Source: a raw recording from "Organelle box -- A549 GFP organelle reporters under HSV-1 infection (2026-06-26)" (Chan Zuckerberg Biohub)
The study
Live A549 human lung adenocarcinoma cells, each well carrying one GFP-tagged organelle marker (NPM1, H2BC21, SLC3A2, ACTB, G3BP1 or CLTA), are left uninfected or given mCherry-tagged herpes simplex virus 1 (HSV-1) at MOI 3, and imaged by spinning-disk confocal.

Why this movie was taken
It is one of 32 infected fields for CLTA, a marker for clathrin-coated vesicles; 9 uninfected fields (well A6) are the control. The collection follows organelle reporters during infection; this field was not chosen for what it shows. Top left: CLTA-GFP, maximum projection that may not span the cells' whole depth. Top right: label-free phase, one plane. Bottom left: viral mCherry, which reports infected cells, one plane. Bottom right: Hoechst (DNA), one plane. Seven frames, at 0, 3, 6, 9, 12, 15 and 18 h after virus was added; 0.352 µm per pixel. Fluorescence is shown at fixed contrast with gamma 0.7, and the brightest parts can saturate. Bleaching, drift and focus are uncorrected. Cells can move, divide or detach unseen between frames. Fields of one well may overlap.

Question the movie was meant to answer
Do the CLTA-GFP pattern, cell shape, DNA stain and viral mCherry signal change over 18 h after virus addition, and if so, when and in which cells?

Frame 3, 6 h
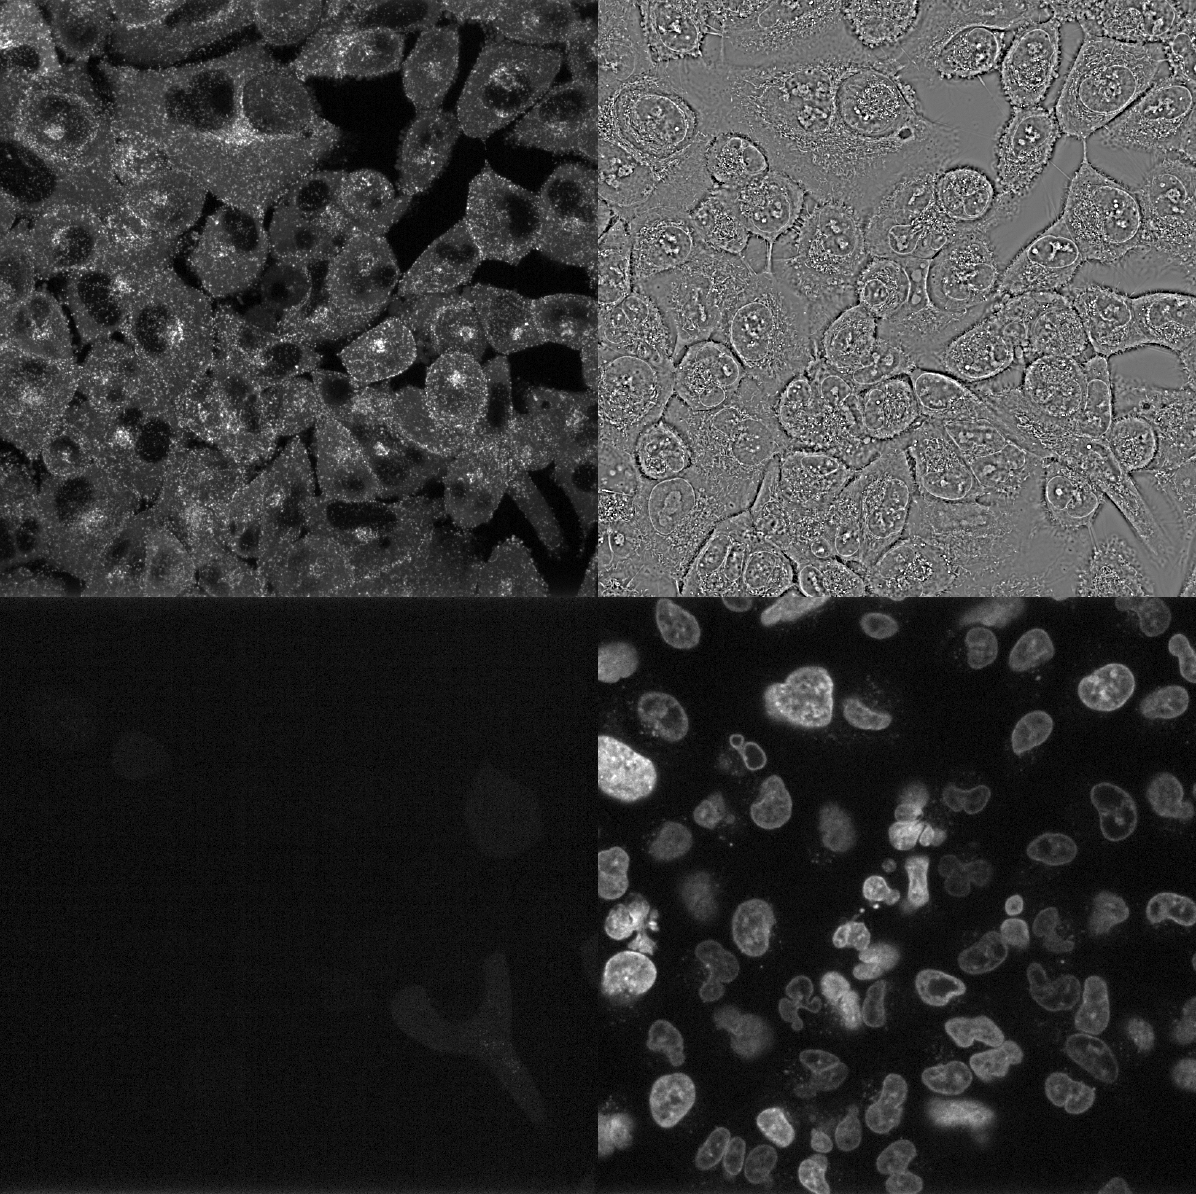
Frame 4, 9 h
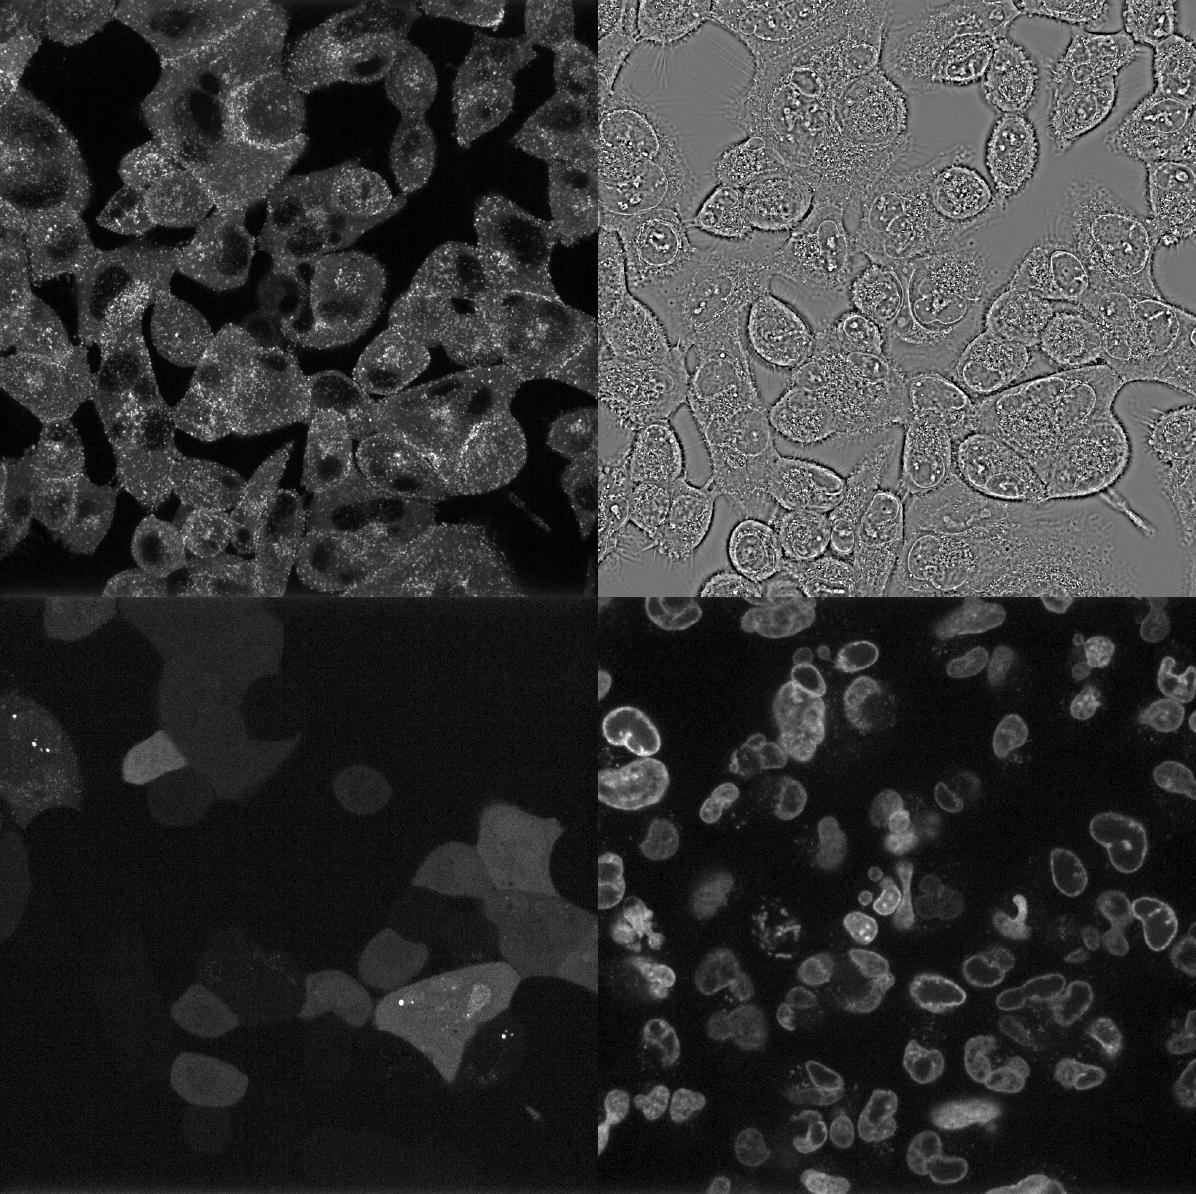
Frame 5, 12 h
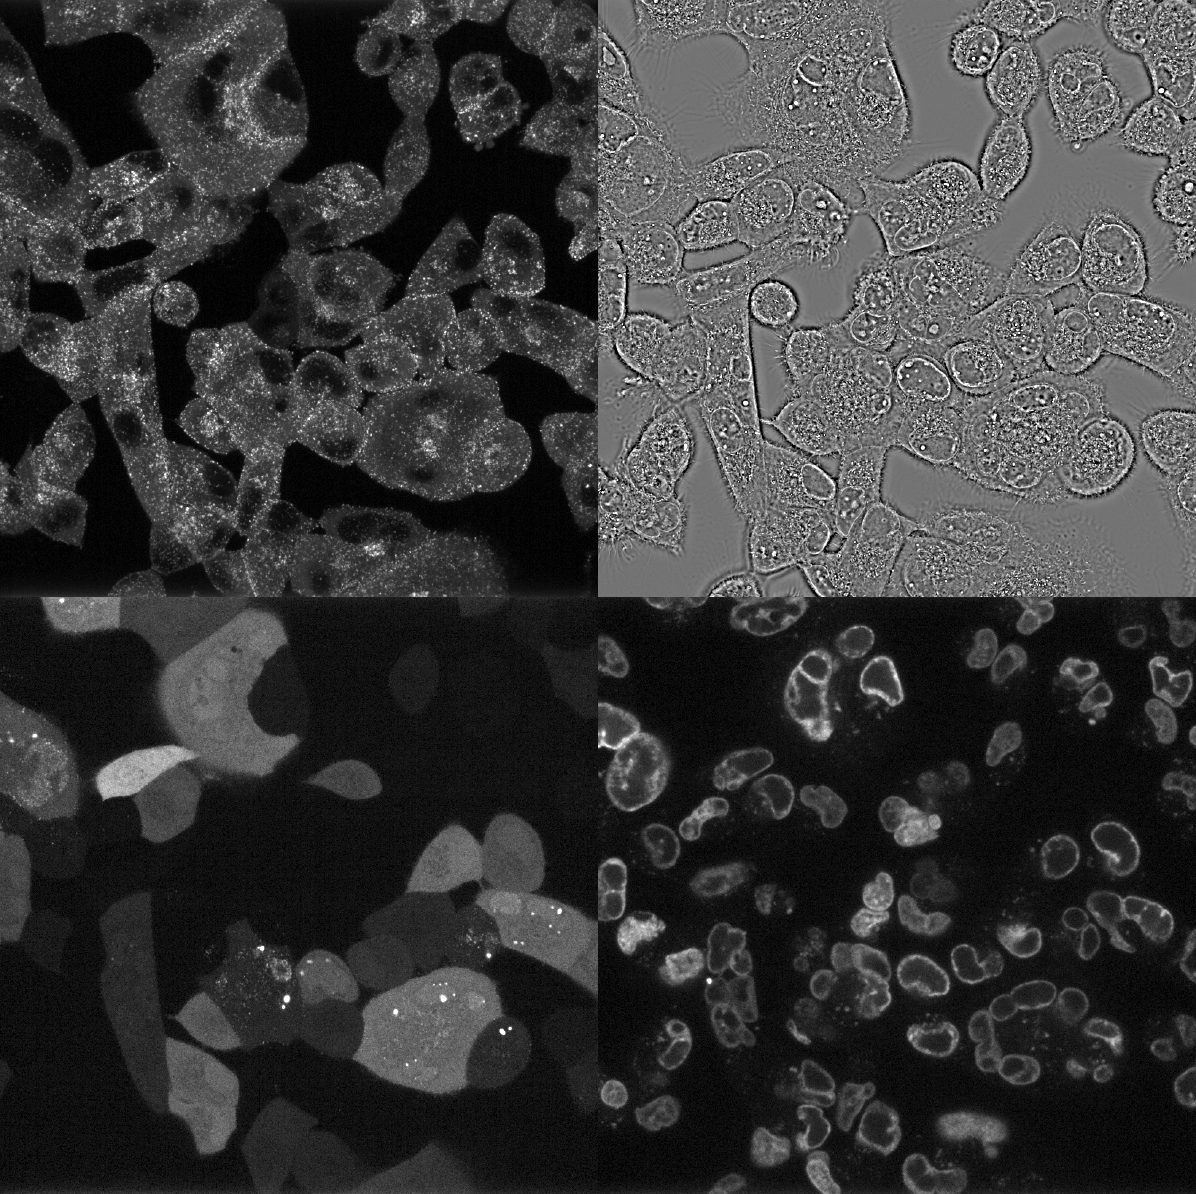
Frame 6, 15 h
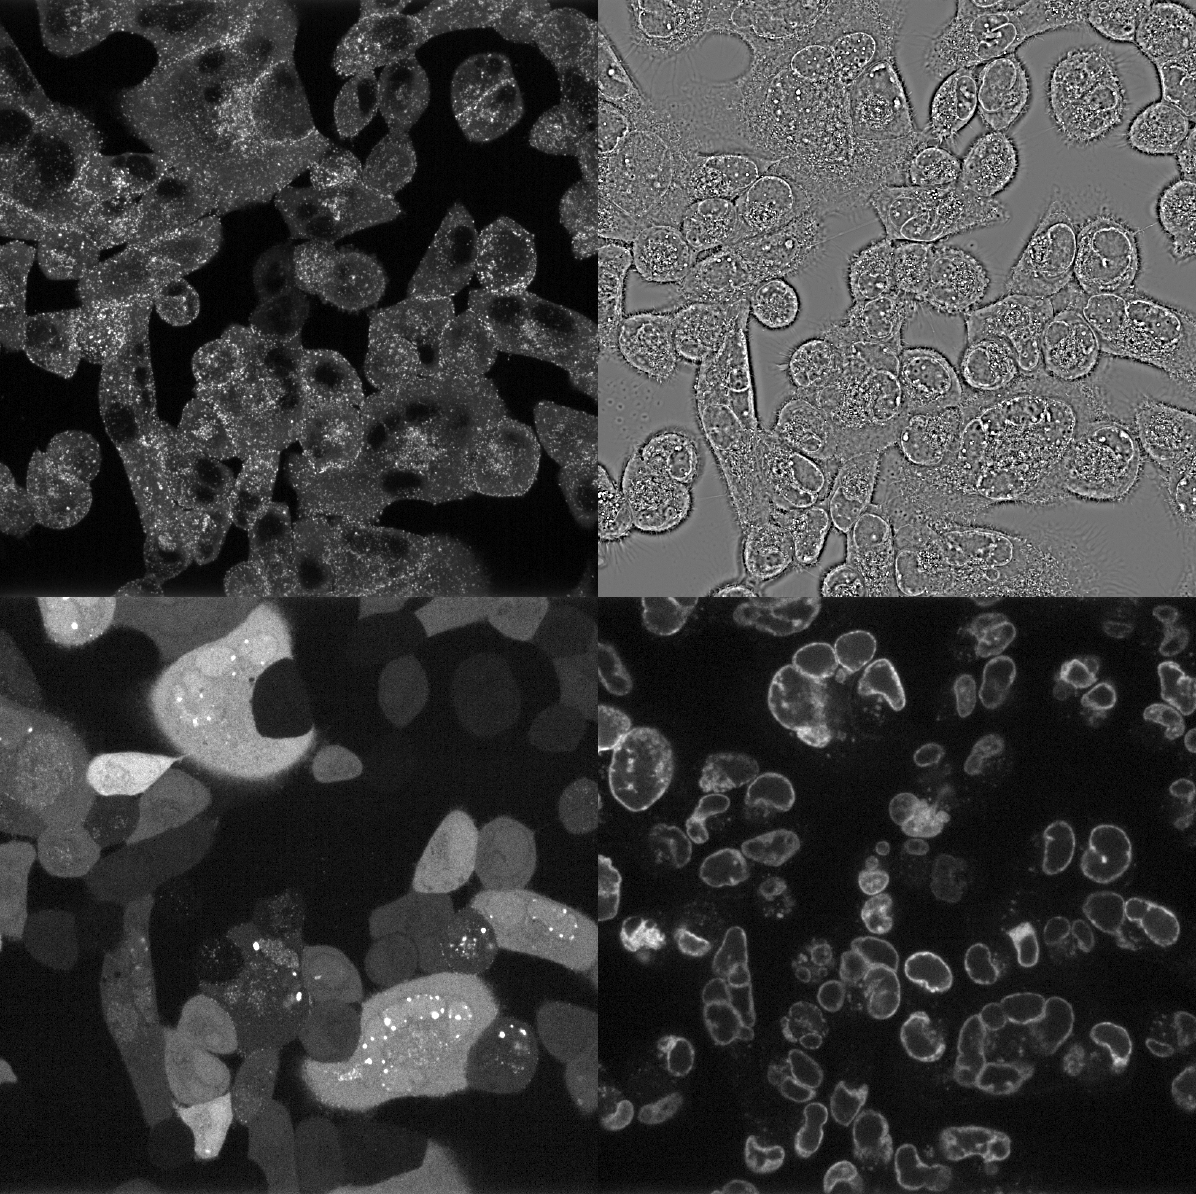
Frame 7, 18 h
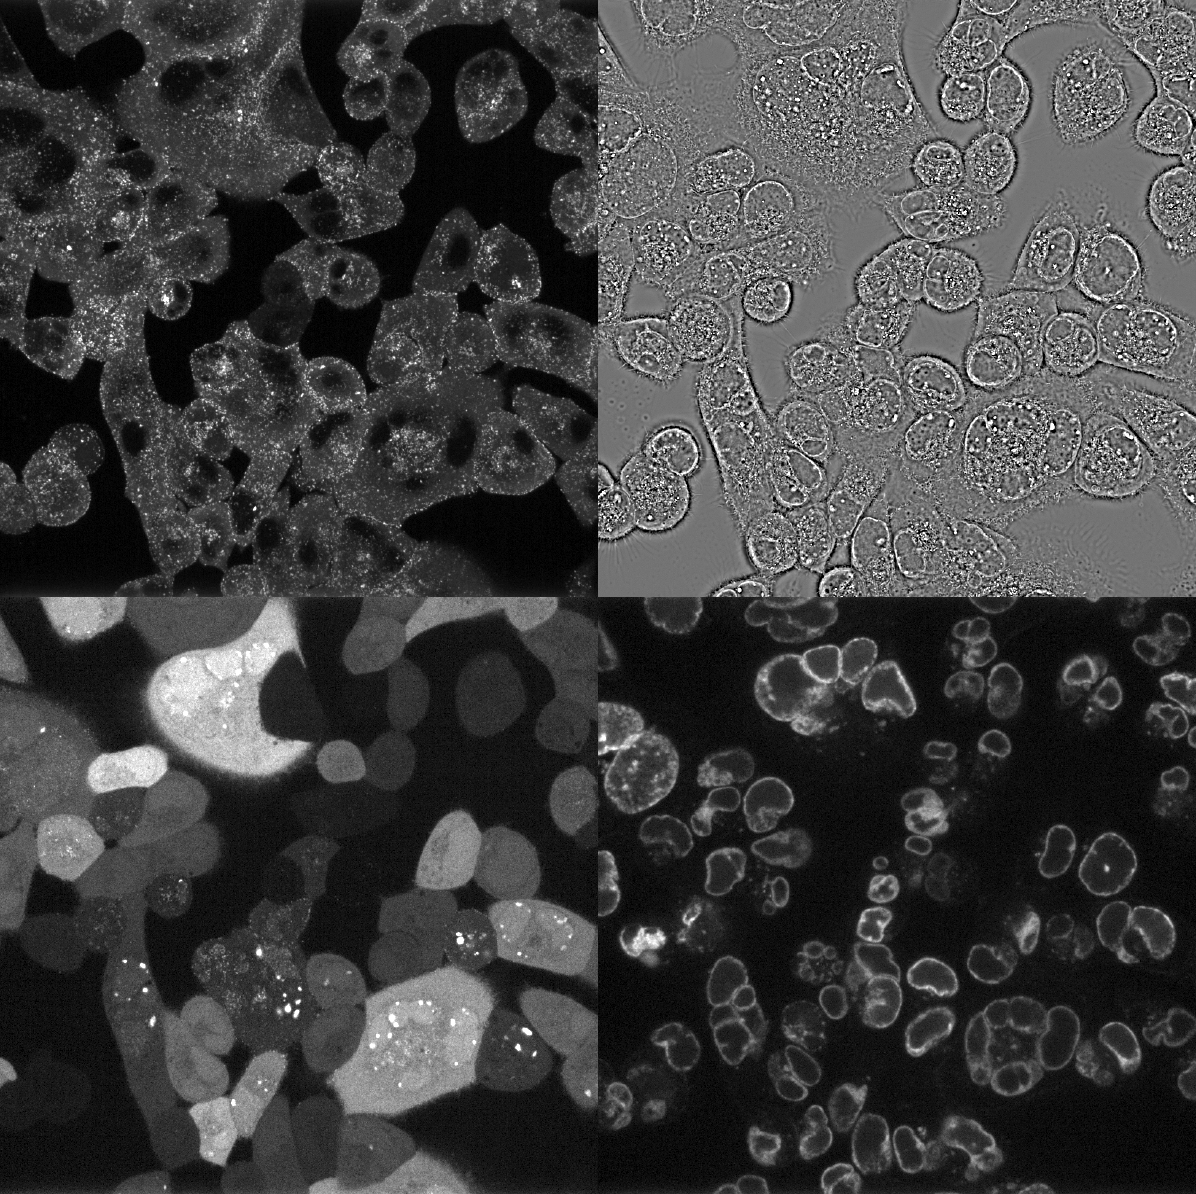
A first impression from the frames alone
Infected cells split into two mCherry patterns: granular with little diffuse signal, or smooth and bright with few specks. Seen: from 9 h the central multinucleate cell carries fine granules over little diffuse mCherry. By 12-18 h it and some dim round cells hold large, very bright specks, while several much brighter cells stay mostly smooth. The fused cell and, later, the giant cell have both. Speck load is therefore not a simple readout of expression. Several speck-rich dim cells touch bright cells. Inference: the specks could be viral assemblies or aggregates made in the cell, or mCherry material taken up from neighbours and kept in lysosomes (mCherry is known to resist acid and proteolysis fairly well). The uptake idea predicts specks without much diffuse signal, as seen, but the movie cannot separate these options. Saturation could hide specks in the brightest cells.

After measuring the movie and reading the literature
Bright viral specks sit mostly inside cell nuclei
In herpes-infected lung cells about three quarters of the brightest red viral specks (695 of 940 detections in four fields) lie within the nuclear outline, which fits viral protein clumped where it gathers better than debris swallowed from neighbours, and cells grade between speckled and smooth instead of forming two clean classes.

The first reader saw cells with bright mCherry specks over little diffuse signal beside bright smooth cells, and asked whether specks are viral assemblies or material taken from neighbours. Nothing here identifies the tagged protein or the contents of a speck; that is untested.

The named cells are as described: the central cell carries up to 22 specks at diffuse 0.03-0.10, the small elongated cell none at 0.5-0.75. Specks recur in 3 of 3 other infected movies and are absent from 2 of 2 uninfected ones. It is not a clean split. Among 201 nuclei, speckling rises loosely with diffuse signal, from 3% in the dimmest bin to 32-37% in the brightest two, and the giant cell turns from smooth to speckled. Detection fails in bright cells: planted specks are recovered well at 12 h but about one time in six at 18 h. Contrast and saturation may thus have produced part of the split.

The new point is position. Of 940 big-speck detections, 695 lie within nuclear outlines, 11 of 11 at first appearance in this movie, above shifted and brightness-matched nulls in all four fields. The same cells recur over time, so these are not 940 independent events. Around well-separated nuclei 85 of 108 are inside, but three small sets (2/6, 1/2, 4/9) are at or below chance. An earlier, border-contaminated detector gave lower shares. Small specks are little or not enriched in nuclei and by 18 h in one field avoid them (13/83). mCherry and Hoechst are single planes, so projection did not create the overlap, though plane mismatch and optical thickness could add some.

So swallowed lysosomal protein is unlikely for most large specks but open for small cytoplasmic ones; the neighbour test was negative and underpowered (10 vs 47 nuclei). In-cell nuclear assemblies or aggregates fit best. Speckled nuclei hold relatively more mCherry at 15 and 18 h, not at 12 h, and do not differ in area or chromatin margination, so 'later stage' is inference.

The nearest paper, on VP26-tagged HSV-1, reports nuclear capsid-protein aggregates that vary with tag, cell type and time; a review calls them dead-end assemblons. Stage variation at MOI 3 is documented. The record's 'fills infected cells' leaves a diffusible reporter caught in nuclear bodies as a live alternative. What remains new is small: a weak link between diffuse level and speck load. Naming the construct, then VP5 and LAMP1 staining, would decide.

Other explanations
1) Uptake from neighbours into lysosomes: about 7% for most large specks, about 30% as a contributor to cytoplasmic specks. For: 26% of big specks (13-18% in main from 12 h, up to 41% in C6_1) and most small ones lie outside nuclei; loose dots lie between cells. Against: nuclear site at first appearance. Neighbour test does not support it: dim speckled nuclei (n=10) vs dim clean (n=47), brightest neighbour 0.22 vs 0.32, p=0.33; too small and unmatched to exclude it.
2) A diffusible reporter or misfolded protein caught in nuclear quality-control bodies (VICE-like) or capsid aggregates: about 20%; not separable here.
3) Cytoplasmic vesicles above, below or in folds of nuclei, or mask errors: about 10%. mCherry and Hoechst are single planes, but optical thickness, plane match and merged nuclei are uncertain; the isolated-nucleus test is positive overall (85/108) but not in every set.
4) Noise or GFP bleed-through: under 3% for the large specks (uninfected movies 0/2; GFP at big specks 0.117 vs ring 0.109, main 18 h), though GFP is slightly higher in every set measured (up to 0.201 vs 0.165), and some threshold-level detections are noise.
5) Saturation and shot noise hiding specks in bright cells: about 40% as a partial cause of the apparent split; excluded for large specks at 12 h in the cells tested.
6) Mixed virus stock: about 5%, untested.

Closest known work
Nearest: PMC3432071 (opened). HSV-1 with fluorescent VP26 forms large nuclear aggregates containing VP5 and VP26, often without capsids, depending on tag, cell type and time; mRFP gives fewest, late. Same: late large nuclear bodies in some cells, grainy nuclei. Differs: known construct, mainly Vero, stained; the passages read do not relate aggregates to diffuse level per cell. PMC4664988 (opened): review; 'assemblons' are dead-end capsid-protein aggregates, seen in wild type too. PMC5977239 (opened): VP26-mNeonGreen HSV-2, nuclear signal and cytoplasmic and membrane puncta, no aggregates. PMC12716837 (opened): eYFP-VP26 puncta in nucleus, cytoplasm and between cells. PMC7948757 (opened): cells at mixed infection stages at MOI 3. PMC6570482 (opened): wide single-cell variation in HSV-1 expression. PMC2752995 (abstract only): VICE nuclear quality-control domains. PMC2346754: not available. Left as new: only the weak link between diffuse level and speck load in A549, which rests on a limited detector.

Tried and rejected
First detector fired on cell borders; with it the big-speck nuclear share was lower (main 100, 79, 65, 66%; C6_1 32% at 18 h, near its area share of 28%), so the size of the effect depends on the detector. Hole filling in the first nuclear mask could include cytoplasm ringed by nuclei, so I repeated with holes over 1500 px left open; results barely changed. Phase density and Hoechst level at specks: no clear link. Nuclear area and rim/core ratio: no difference. In a check 'brightB' at 15 h is a misplaced seed and ignored; the dim upper cell's masks are fragmentary.

